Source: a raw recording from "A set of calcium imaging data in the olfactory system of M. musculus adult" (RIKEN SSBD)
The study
In vivo two-photon GCaMP imaging of the adult mouse olfactory system (sensory neuron cell bodies, their axon terminals in glomeruli, and mitral/tufted cells), comparing activity during nasal airflow and during odors at several dilutions.

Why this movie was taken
It is one trial of a series with valeraldehyde or benzaldehyde under periodic or continuous airflow. This one is valeraldehyde 1:100 with periodic airflow, one artificial sniff per 0.6 s (odor and airflow inferred from labels, the sniff timing also from the series' signals). The tissue is olfactory bulb, mitral/tufted cells, inferred to be dendrites in glomeruli; GCaMP variant and genotype are not recorded. Both panels show the same 509 x 24 µm strip, 0.66 µm per pixel. Top: gray fluorescence, fixed contrast, lightly smoothed. Bottom: dF/F against the mean of 47-52 s, blurred by 4 µm: black no change, red +30%, yellow +80%, white +150% or more, blue -25%, cyan -50%. 207 frames, 0.106 s apart, each the mean of 3 scans, cover 47.0-68.8 s of a 76 s recording. Odor onset, about 54 s, is inferred, not recorded; its end is unknown. No breathing trace; motion and bleaching are uncorrected, so shifts or focus changes can mimic dF/F changes. The trial was not selected and may be uneventful.

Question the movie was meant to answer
Does fluorescence along the strip change with the artificial sniffs or around the inferred odor time, and if so where, when and in which direction?

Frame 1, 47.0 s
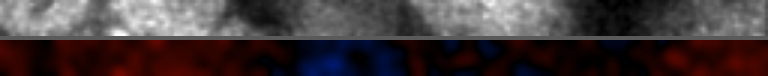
Mitral and tufted cells, the output neurons of the olfactory bulb, probably fill this strip with dendritic tufts gathered into about five glomeruli, seen as GCaMP-bright patches tens of micrometres to about 100 µm wide with darker gaps between them. In mice, each glomerulus collects axons from sensory neurons expressing one odorant receptor. These axons release glutamate onto the tufts, while periglomerular and short-axon cells shape the response, largely through inhibition. Calcium entering active dendrites brightens GCaMP, and a drop below baseline can mean less tonic firing. Airflow alone can also drive the circuit, since many sensory neurons respond to mechanical pressure as well as odorants.

The experiment asks how valeraldehyde, expected near 54 s, adds to or disrupts activity paced by artificial sniffs every 0.6 s.

Before odor, the glomeruli are not all in the same state. The two bright ones at one end and the one at the far end sit modestly above their own baseline means, the dim middle glomerulus sits below, and its bright neighbour is close to baseline. They may be at different phases of the sniff cycle, but one frame cannot separate this from noise, slow drift or slight tissue motion.

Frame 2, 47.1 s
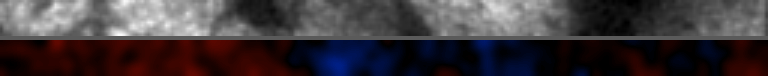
The tufts keep nearly the same pattern 0.1 s later, about a sixth of a sniff cycle. The two bright glomeruli at one end stay modestly above baseline and the dim middle one stays below, so these offsets are unlikely to be pure frame-by-frame noise. Slow drift or a small focus difference could still produce them, as could glomeruli held at different phases of the sniff.

The far-end glomerulus loses most of its mild elevation, from about +7% to +1%, and the bright neighbour of the middle glomerulus slips from near baseline to slightly below it. Calcium clearing from tufts between sniffs could do this, because calcium extrusion and GCaMP unbinding would lower the signal once input pauses. The dips are small and patchy, but averaged over a whole glomerulus they exceed the frame-to-frame scatter of roughly 1%, especially at the far end. They may be the start of a fall between airflow pulses, though one step cannot show that. A sniff-driven rhythm would have to return about every six frames.

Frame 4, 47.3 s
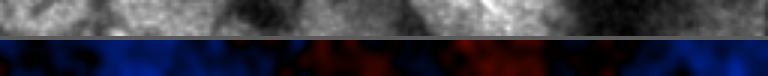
The glomeruli reverse their states within 0.2 s, about a third of a sniff cycle. The tufts of the two bright end glomeruli pass from modestly above baseline, through near baseline, to modestly below it. Over the same interval, the dim middle glomerulus and its bright neighbour rise from below baseline to slightly above. The far-end glomerulus sinks further.

Each sign change covers a whole glomerulus and builds over successive frames, so the slow drift I suggested earlier cannot explain it, and flicker becomes less likely. Probably the airflow pulses drive these glomeruli at different phases: calcium clears from one set of tufts as input or reduced inhibition lets it enter another. Differences in receptor input latency or in periglomerular inhibition could set such offsets, as phase differences between mitral and tufted cells are known from other work.

A small focus shift could also brighten some glomeruli while dimming others. Only a return near 47.7 s would support sniff locking.

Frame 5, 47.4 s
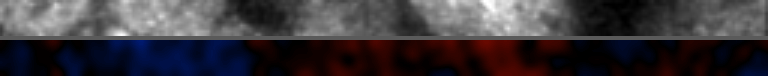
The far-end glomerulus now joins the rise, its tufts recovering within one frame from clearly below baseline to around or slightly above it. The second bright glomerulus at the opposite end has also passed its minimum and starts up more slowly, from about -8% to -6%, while the outermost one is mostly near baseline. The dim middle glomerulus and its bright neighbour started climbing earlier and stay modestly elevated.

The glomeruli therefore turn upward in two steps: the middle pair first, then the far end and the second bright glomerulus, with the far end faster. Probably one airflow pulse recruits them at different latencies, set by how quickly their sensory neurons respond and how long periglomerular inhibition holds the tufts down. A jump in one frame fits calcium entering during a burst of firing better than slow drift does.

The glomerular outlines hold their places, so a sideways shift is unlikely, but a small tilt or focus change could still brighten some glomeruli alone. The next test is whether the two bright end glomeruli recover by about 47.6 s.

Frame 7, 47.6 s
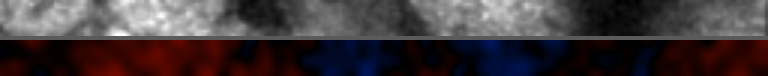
The second bright glomerulus recovers on schedule, its tufts rising from clearly below baseline to above it in about 0.1 s and then a little further. The outermost one follows more weakly and patchily, and the far-end glomerulus keeps climbing. Meanwhile the middle glomerulus and its bright neighbour sink from mild elevation to below baseline over two frames. This nearly restores the pattern at 47.0 s, one sniff period ago. The far end leads the second bright glomerulus by a frame or less, so the system still looks like an early pair and a late group, now nearly opposite in phase.

Probably each airflow pulse excites one group, bringing a rapid calcium rise. Clearance and perhaps lateral inhibition lower calcium in the other until it fires later in the cycle. One return cannot establish sniff locking, because chance or focus changes paced by airflow or breathing could produce it too. Repetition over several cycles would strengthen the rhythm, but not exclude motion.

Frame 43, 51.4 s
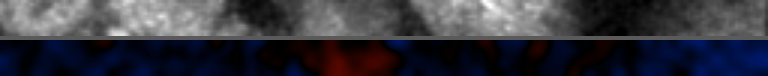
The tufts are still cycling at the airflow period of about 0.6 s. The swings remain small, within about 10% of baseline for a whole glomerulus, so the circuit looks essentially as it did at 47.6 s, with no new response before the inferred odor onset. The second bright glomerulus peaks again near 51.2 s, six sniff periods after 47.6 s, which strengthens sniff locking.

This cycle shows the stagger in full. The middle glomerulus rises first, near 50.9 s, and its bright neighbour follows weakly. The far end then peaks near 51.1 s and the second bright glomerulus about a frame later. The far end also falls first, and the middle one is rising again by 51.4 s. The early pair and the late group are thus nearly half a cycle apart, with a smaller lag inside the late group. Probably each pulse recruits glomeruli at different latencies, with inhibition and calcium clearance shaping the falls.

A single rigid focus shift fits these lags poorly, and the tissue outlines show no sideways movement at the sniff rate. An oblique process in the bright neighbour sharpens and fades roughly with the brightness of its glomerulus, which calcium alone could do, although a small airflow-paced focus change is not excluded.

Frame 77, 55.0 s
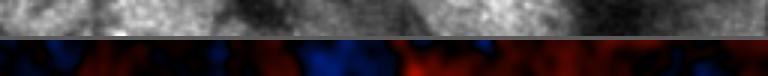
The bright neighbour of the middle glomerulus now answers strongly, probably to one of the first odor-laden airflow pulses. Its tufts jump from near baseline at 54.4 s to about +20% at 54.5 s. They peak near +30% around 54.6-54.7 s, reaching +40% in places, then fall almost to baseline by 55.0 s. Until now this glomerulus followed the airflow only weakly, by about 4% either way. The likely cause is valeraldehyde acting on its sensory neurons, so that a synchronous glutamate volley drives a brief burst in the tufts. Feedback inhibition and calcium clearance probably end it within the sniff.

The other glomeruli are not recruited this way. The far end rises to about +10%, slightly more than on earlier sniffs, and the second bright glomerulus peaks near 54.8-54.9 s, roughly on its old schedule. The middle one barely rises on this pulse and slides to about -6% at 55.0 s, although six sniff periods earlier it was rising. Lateral inhibition from its neighbour could delay or suppress it, and so could valeraldehyde reducing its own sensory input.

The response fills one glomerulus to its borders, which fits activity better than a focus shift, though tissue motion may contribute to the residual at its edge. Recurrence on the next sniffs would support an odor effect.

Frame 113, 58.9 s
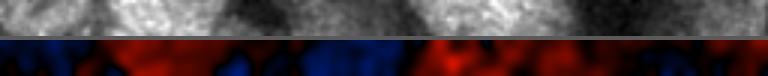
The odor-period circuit has moved from one early burst to a new, glomerulus-specific state, still paced by the airflow. From the second odor-laden pulse, near 55.4 s, the second bright glomerulus stays above baseline throughout each sniff, swinging between about +5% and +19%. Before odor it dipped below baseline between peaks, so its tufts probably receive a stronger or longer drive that calcium clearance cannot erase within 0.6 s. This revises my impression that only the middle glomerulus's bright neighbour was recruited.

That neighbour bursts again on every pulse. Its peaks fall from about +22% to +12%, but its troughs sink as well, from near baseline to about -9% at 58.6 s. Each pulse therefore still adds nearly as much calcium, while the level beneath it declines. Growing inhibition or falling tonic input could lower that level; simple loss of the odor-driven burst fits less well.

The middle glomerulus loses most of its rhythm and stays 3-10% below baseline through every cycle, which favours suppression over the delay I considered. Lateral inhibition or reduced sensory input could do this. Other imaging found that suppression in mitral and tufted dendrites nearly always came with reduced glutamate input [PMC8059884]. The outermost glomerulus is only slightly depressed, which slow drift could explain. Uniform bleaching cannot explain opposite signs, but a lasting focus change could contribute.

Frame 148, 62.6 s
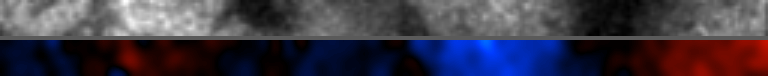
The glomerulus that valeraldehyde probably excited has swung into lasting suppression. The middle glomerulus's bright neighbour gives its last burst above baseline, about +9%, at 60.0 s. It fails to rise on the next pulse and sinks over about 0.8 s to -22% by 61.1 s, then cycles between about -16% and -25%. Calcium below its pre-odor mean suggests that tonic firing has fallen, while the airflow rhythm survives at about its pre-odor size. That rhythm has changed its timing: the tufts are now lowest when the middle glomerulus peaks, whereas before odor the two rose together.

The other glomeruli change within about a second, which probably marks the end of the odor. The far end swells from 60.6 s and reaches +17-18% on its peaks, more than before odor. The middle glomerulus recovers its rise abruptly at 61.1 s, so its suppression was reversible. The second bright glomerulus loses its sustained elevation from about 61 s and dips below baseline again by 62.3 s. The outermost one stays slightly depressed.

In the suppressed glomerulus, reduced firing of adapted sensory neurons, persistent periglomerular inhibition or afterhyperpolarisation of the output neurons could each act. The far end's larger swing might reflect reduced lateral inhibition. Opposite, glomerulus-specific changes fit a whole-field focus change poorly.

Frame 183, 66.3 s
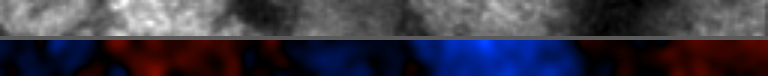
The mitral and tufted tufts in the middle glomerulus's bright neighbour remain suppressed, roughly 12-22% below baseline through the whole sniff, about six airflow periods after the last note and only slightly eased. Afterhyperpolarisation from the odor-period bursts is therefore a less likely sole cause. Adaptation of its sensory neurons, which could lower their tonic firing, or sustained periglomerular inhibition fits better.

Airflow still drives the rest of the circuit in its old order. The middle glomerulus peaks at about 65.8 s, the far end climbs from below baseline to about +17% by 66.0 s, and the second bright glomerulus peaks near 66.2 s. The outermost one stays slightly depressed.

The suppressed glomerulus is lowest while the middle one peaks and eases by about 10% of baseline as the later glomeruli rise, whereas it rose with the middle one early in the movie. This swing is as large as before odor, so airflow still modulates the tufts, but about 0.2 s later in the cycle. Probably its early excitation is lost or overridden by inhibition, leaving a late input or a rebound. Stray fluorescence from other glomeruli or airflow-paced motion could contribute to the rhythm, and a lasting local focus change also remains possible.

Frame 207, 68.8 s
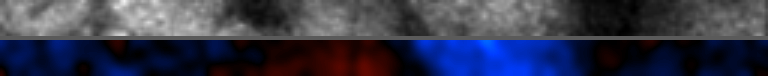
The airflow rhythm and the local suppression coexist to the end of the movie. The middle glomerulus's bright neighbour has recovered little: its tufts stay roughly 13-20% below baseline, deepest near 68.3 s as the middle glomerulus peaks and easing near 68.6 s. Its drop began near 60.3 s and has now lasted about 8.5 s, so a sustained loss of sensory drive or prolonged inhibition remains likelier than a brief after-effect of spiking, though a local focus change is not excluded.

The other output neurons still respond to each pulse. The middle glomerulus peaks near +12% at 68.3 s, somewhat above its usual pre-odor peaks, the far end reaches about +15% at 68.5 s, and the second bright glomerulus peaks near +6% at 68.5-68.6 s. All three fall within two or three frames, and the middle one is rising again by 68.8 s, so calcium is entering and clearing on every sniff.

Overall, airflow sets the pace, while the valeraldehyde period probably changed several glomeruli in different ways. One passed from repeated bursts to lasting suppression with a later phase, the second bright one was raised and the middle one depressed for about six seconds, and the far end came out with larger swings. With one trial and no odor record, that cause stays inferred.

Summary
Mitral and tufted cell dendrites, probably gathered into about five glomeruli, admit calcium when each airflow pulse excites them and clear it before the next. From 47 to 54 s their GCaMP signal cycles every 0.6 s, within about 10% of baseline. The middle glomerulus and its bright neighbour peak first. The far end and the second bright glomerulus follow 0.2-0.3 s later, probably reflecting different input latencies and local inhibition.

At about 54.5 s the bright neighbour fires a strong burst (about +30%, +40% in places). Bursts repeat on every pulse until 60.0 s, with peaks falling to +9%. Their troughs sink too, so each burst after the first stays nearly as large while the level beneath it declines. This fits falling tonic input or growing inhibition better than a vanishing odor burst. From about 55.4 to 61 s the second bright glomerulus stays elevated (+5 to +19%), while the middle one stays depressed (up to -10%) and nearly loses its rhythm.

From about 60.3 s the neighbour sinks over 0.8 s to about -22%. It is lowest near 61-63 s and eases only to about -16% by 68.8 s. Meanwhile the middle glomerulus regains its rhythm and the far end swings more than before.

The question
Largely answered. Fluorescence changes with the artificial sniffs: four glomeruli clearly rise and fall every 0.6 s before odor and afterwards, and the outermost one does so weakly. Before odor, a trial under continuous airflow lacks this rhythm. Fluorescence also changes around the inferred odor time: the neighbour goes up from 54.5 s and down from 60.3 s, the second bright glomerulus up and the middle one down from about 55 to 61 s. A second valeraldehyde trial and a continuous-airflow trial repeat these directions, and benzaldehyde gives a different pattern, with far stronger excitation of the two bright end glomeruli. The tissue shows no sniff-paced sideways shift. Neural activity is therefore much likelier than motion, but without an odor or breathing record the odor's timing stays inferred and small focus changes are not excluded.

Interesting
1. The neighbour's suppression starts about six seconds after its first burst, as the other glomeruli also switch state, and lasts at least 8.5 s. Odor offset may unmask inhibition or reduced firing of adapted sensory neurons. The drop is clear and repeats across trials; the offset link is a guess. Vary odor duration with a recorded valve signal, and image sensory axon terminals.

2. The suppressed glomerulus keeps an airflow rhythm of its old size, but about 0.2 s later in the sniff, so that it is lowest when the middle glomerulus peaks. Odor may thus alter the timing as well as the level of output. I am fairly confident of the shift, less of its origin. Change airflow rate, co-image a calcium-independent fluorophore, and block inhibition locally.

3. The middle glomerulus loses its rise while its neighbour is excited, then regains it at 61.1 s. Lateral inhibition is possible, with low confidence: in other imaging, such suppression nearly always came with reduced glutamate input [PMC8059884]. Stimulate the neighbour alone optogenetically, and image glutamate together with calcium.

